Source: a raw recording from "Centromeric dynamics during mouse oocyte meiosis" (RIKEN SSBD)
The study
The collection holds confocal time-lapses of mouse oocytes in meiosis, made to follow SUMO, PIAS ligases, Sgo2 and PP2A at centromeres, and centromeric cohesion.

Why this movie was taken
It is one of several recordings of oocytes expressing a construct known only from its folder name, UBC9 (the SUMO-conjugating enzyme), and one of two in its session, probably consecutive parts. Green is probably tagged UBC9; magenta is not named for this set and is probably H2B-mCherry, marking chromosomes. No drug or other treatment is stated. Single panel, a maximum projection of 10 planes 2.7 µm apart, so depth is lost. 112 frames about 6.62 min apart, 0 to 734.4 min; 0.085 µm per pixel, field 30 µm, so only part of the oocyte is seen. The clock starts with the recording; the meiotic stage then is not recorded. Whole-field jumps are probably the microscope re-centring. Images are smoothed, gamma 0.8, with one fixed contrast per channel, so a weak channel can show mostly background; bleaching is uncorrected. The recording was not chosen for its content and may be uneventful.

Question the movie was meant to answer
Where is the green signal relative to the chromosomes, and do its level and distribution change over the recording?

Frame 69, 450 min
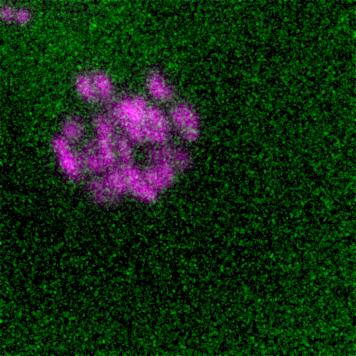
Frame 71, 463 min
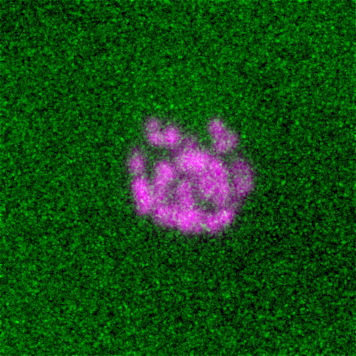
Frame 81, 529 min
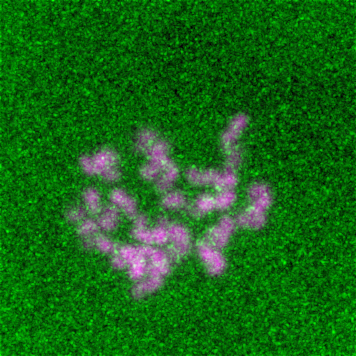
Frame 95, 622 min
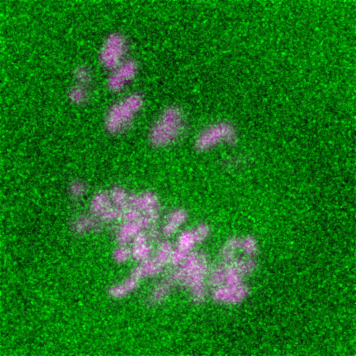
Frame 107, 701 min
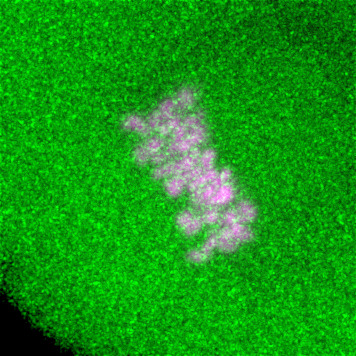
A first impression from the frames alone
Two post-anaphase chromosome sets meet and seem partly to merge. Seen: anaphase I puts two groups over 10 µm apart at 437 min. From 556-562 min a compact group and a second group of condensed bodies share the field. They touch at about 589-602 min, the band lengthens, and several bodies remain outside it at 622 min. Established: the polar-body set normally leaves the egg's spindle permanently. Inference: polar body extrusion failed or reversed, and one meiosis II spindle captured dyads from both sets. Altered SUMO conjugation from the construct, light damage or chance could be the cause. A polar body overlapping in projection remains possible.

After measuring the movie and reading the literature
Two chromosome sets overlap; no merger shown
After the first meiotic division a second chromosome set touches the egg's own set in one flattened movie, but the final plate shows no more chromosome signal than the egg's own set had before, so a large merger is unlikely; whether the sets lay in the same cell, or a few chromosomes were exchanged, cannot be tested here.

When a mouse oocyte completes meiosis I, half its chromosomes go to a polar body and half stay for a second spindle (established). The first reader saw the sets meet and proposed that one spindle captured dyads from both. The decisive tests, depth, a membrane and a dyad count, cannot be run on this projection.

The meeting is seen in 1 oocyte. Anaphase I is at 437 min, 15 µm apart. A second set enters at 556 min, the masks join at 589 min, and bodies remain outside at 622 min.

A large merger should leave a plate that reads like two sets. With two-set content in meiosis I, 26 edge-on frames of this cell read 7,003-9,684. The retained set read 5,697-6,772. The final plate, also edge-on, reads 5,188-5,685 in 8 of 8 measured frames. Peaks go from 49-52 to 70-78 with both sets in view, then to 35-41, against 36-37 in a sister oocyte's plate. Signal outside the plate falls from about 5,500 to nearly zero by 629 min: most of the second set left view.

Three measurements go against this reading. The signal is compressed: one set reads 0.70 of the two-set value here, 0.76 and 0.81 in two other oocytes, so a few extra dyads could hide. The edge-on plate rises from about 4,000 at 582 min to about 5,450. One of two comparison oocytes, L10, shows a similar rise with no second set in the frames viewed; the other rises about 10%. Green around the second set equals that around the plate, with no polar-body outline.

Projection could produce the meeting. The last outlying bodies turn to faint blurs within one frame while the plate stays bright, suggesting different depths (inferred). In 1 of 2 comparison oocytes, L27, an outlined polar body brings its chromosomes against the plate in projection. Rotation of the oocyte or polar body would suffice, but is untested. Stragglers of the egg's own set explain some apparent captures; their identity between frames is inferred.

A merger was seen in 0 of 2 informative movies. No effect of UBC9 can be inferred from one cell without an untreated control. The record has no paper text and the source paper was not found. The nearest paper opened, PMC3128265, reports failed polar-body extrusion after Spire depletion; nothing here is established as new beyond it. Best reading: overlap in a flattened image, about 75%; failed extrusion with or without capture of a few dyads, about 21%.

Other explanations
A. Polar-body extrusion failed or reversed, both sets in one cytoplasm, second set not taken up: about 11%. For: equal green around both sets, no outline. Against: most of the second set leaves view within six frames. Needs a membrane marker; not testable here.
B. As A, with a few bodies captured: about 10%. For: rise of the edge-on plate from about 4,000 to 5,450; bodies beside the plate at frames 93-101; frame 97 peak count. Against: the final signal does not exceed that of the set before contact, and frames 86-87 with stragglers already read 5,200. The measure cannot exclude a gain of a few dyads.
C. Large merger: about 1%. Final plate below all 26 edge-on two-set frames, and peaks 35-41 against 70-78.
D. Foreign chromosomes or spliced frames: about 3%. No duplicate frames at 80-103; a neighbouring cell is not strictly excluded.
A UBC9-construct effect is untested: 1 cell, no uninjected control.

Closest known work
PMC3128265 (opened in passages), the nearest: Spire1/2-depleted mouse oocytes fail polar-body extrusion by cytokinetic defects, and it cites the same for Fmn2 loss. Same: the failed-extrusion scenario. Differs: a depletion with scored cytokinesis in many oocytes; here 1 cell without a membrane marker and with a one-set plate signal.
PMC3878103 (opened in passages): MKlp2 inhibitor blocks extrusion, with arrest at metaphase I or telophase I. Differs: this cell goes on to form a meiosis II plate.
PMC10979585 (opened, search words gave no match; abstract): KIFC3 disruption, defective extrusion.
PMC11095938 (not opened; abstract): FMNL2 depletion, failed extrusion or large polar bodies.
Left as new: nothing established. No paper found describes this overlap, but it needs no new biology.

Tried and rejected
Green gap as a membrane test: a dim band of about 79-95 lies between the sets at frames 86-89, but a projection cannot tell a boundary from spindle-zone enrichment. Green on second-set bodies as a compartment test: not discriminating at frames 86-91. Dyad count in the final plate: too crowded. Peak counts depend on orientation (49-52 face-on and 35-41 edge-on both fit one set), so they only support. My first draft said the signal detects the halving at anaphase; a check shows a drop of only about 30%, so that claim is withdrawn. The draft's statement that a straggler was followed back into the plate is narrowed to inferred identity.

